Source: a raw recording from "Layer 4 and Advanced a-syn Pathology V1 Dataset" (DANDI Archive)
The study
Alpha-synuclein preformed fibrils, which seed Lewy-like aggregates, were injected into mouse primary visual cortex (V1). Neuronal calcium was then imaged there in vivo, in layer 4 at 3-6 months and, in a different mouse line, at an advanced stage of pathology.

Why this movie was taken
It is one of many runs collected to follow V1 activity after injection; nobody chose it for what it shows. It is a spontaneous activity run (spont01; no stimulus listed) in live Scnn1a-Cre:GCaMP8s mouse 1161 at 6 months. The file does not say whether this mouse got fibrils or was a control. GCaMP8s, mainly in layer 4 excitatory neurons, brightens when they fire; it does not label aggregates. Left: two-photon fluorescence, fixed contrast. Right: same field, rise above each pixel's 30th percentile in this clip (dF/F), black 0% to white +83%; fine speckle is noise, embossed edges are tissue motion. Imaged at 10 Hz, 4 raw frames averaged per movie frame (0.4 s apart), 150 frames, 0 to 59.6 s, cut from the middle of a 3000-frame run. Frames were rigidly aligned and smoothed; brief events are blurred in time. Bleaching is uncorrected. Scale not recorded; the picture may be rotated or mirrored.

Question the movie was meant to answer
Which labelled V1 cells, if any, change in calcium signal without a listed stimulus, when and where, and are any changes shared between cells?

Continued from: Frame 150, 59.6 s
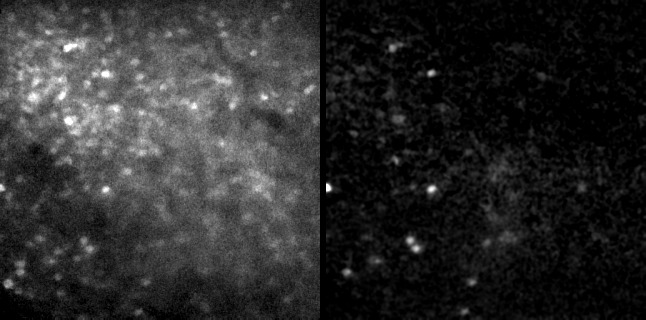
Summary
Layer 4 excitatory neurons in V1 combine thalamic input with recurrent excitation, held in check by inhibition. Spikes admit calcium, GCaMP8s reports it, and pumps and exchangers then clear it. Without a listed stimulus, firing was sparse at any moment but partly shared. Only a few somata stood out at 0.0 s, and some dense-cluster cells stayed moderately raised to about 13 s. From 14.4 s more neurons joined in steps, up to about 30 at 16.8 s. At 15.6 s far-apart neurons switched on in one frame and, with others that followed, formed a scattered set that stayed on until it faded together at 22-24 s. Another set was recruited at 22.0 s and peaked at 22.8 s with about 32 cells raised, the most in the clip. Activity then passed between individual cells to about 38 s, with a brief flash shared by distant cells at 38.8 s. Compact local groups switched on near 39.6 s and at 48.0-48.4 s. The scattered set returned at 46.4 s, waned by 57.2 s and rose again at 58.0 s. Elevations this long probably mean repeated spiking, so slow shared drive seems to set when the scattered set is active, while each cell's own excitability or inhibition shapes the rest.

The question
The movie answers this partly. Many scattered labelled neurons change, mostly in the dense cluster and around the dim region, while several bright somata show little rise. The best evidence for shared change is the scattered set: 18 neurons followed the cell bordering the dim region (correlation above 0.6), against at most 8 in 300 versions with the cells' timings shifted at random. Their shared time course did not follow the field-wide rises and dips (correlation 0.1), and sideways tissue movement was far smaller than a soma. A small lasting change of focus is not excluded, because fine texture between the cells changed at the same times, though vessel outlines did not, and somata normally change little when displaced a few microns in depth (PMC7318612). The 39.6 and 48.4 s groups are good evidence of local sharing; the 22.0 s event is supported by its members' separate later courses. What drives these events, and any effect of fibrils, remain unanswered.

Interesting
First, the scattered set was on at 15.6-23 s, nearly silent from about 25 to 46 s, and on again from 46.4 s. Five of its members correlated at 0.84-0.94 here but averaged about 0.2 in a gratings run of the same field, so they are not simply tied together by the optics. Arousal or running is a natural candidate, but in other work layer 4 responses to running were like those of layer 2/3, and excitatory cells were largely non-responsive to it in darkness (PMC5030095). I am confident of the co-activity, less so of its cause. Pupil, running and a depth marker over all 3000 frames would separate arousal from focus.

Second, the dense-cluster pair strengthened leader-first near 14.4-16.4 s and again near 46.4 s. Both belong, at least partly, to the scattered set, so common input reaching two thresholds is as likely as a connection. Unsaturated, neuropil-subtracted 10 Hz traces could test the lag, and single-cell optogenetic stimulation could test the connection.

Third, the groups near 39.6 and 48.4 s lie in the same part of the cluster but share only one strongly responding cell, so neighbouring tissue can be engaged through different neurons. Two events are few. Tracked cells and shuffled event times across the full run would show whether either group recurs, and comparing fibril and control mice with aggregate staining could test a link to pathology.

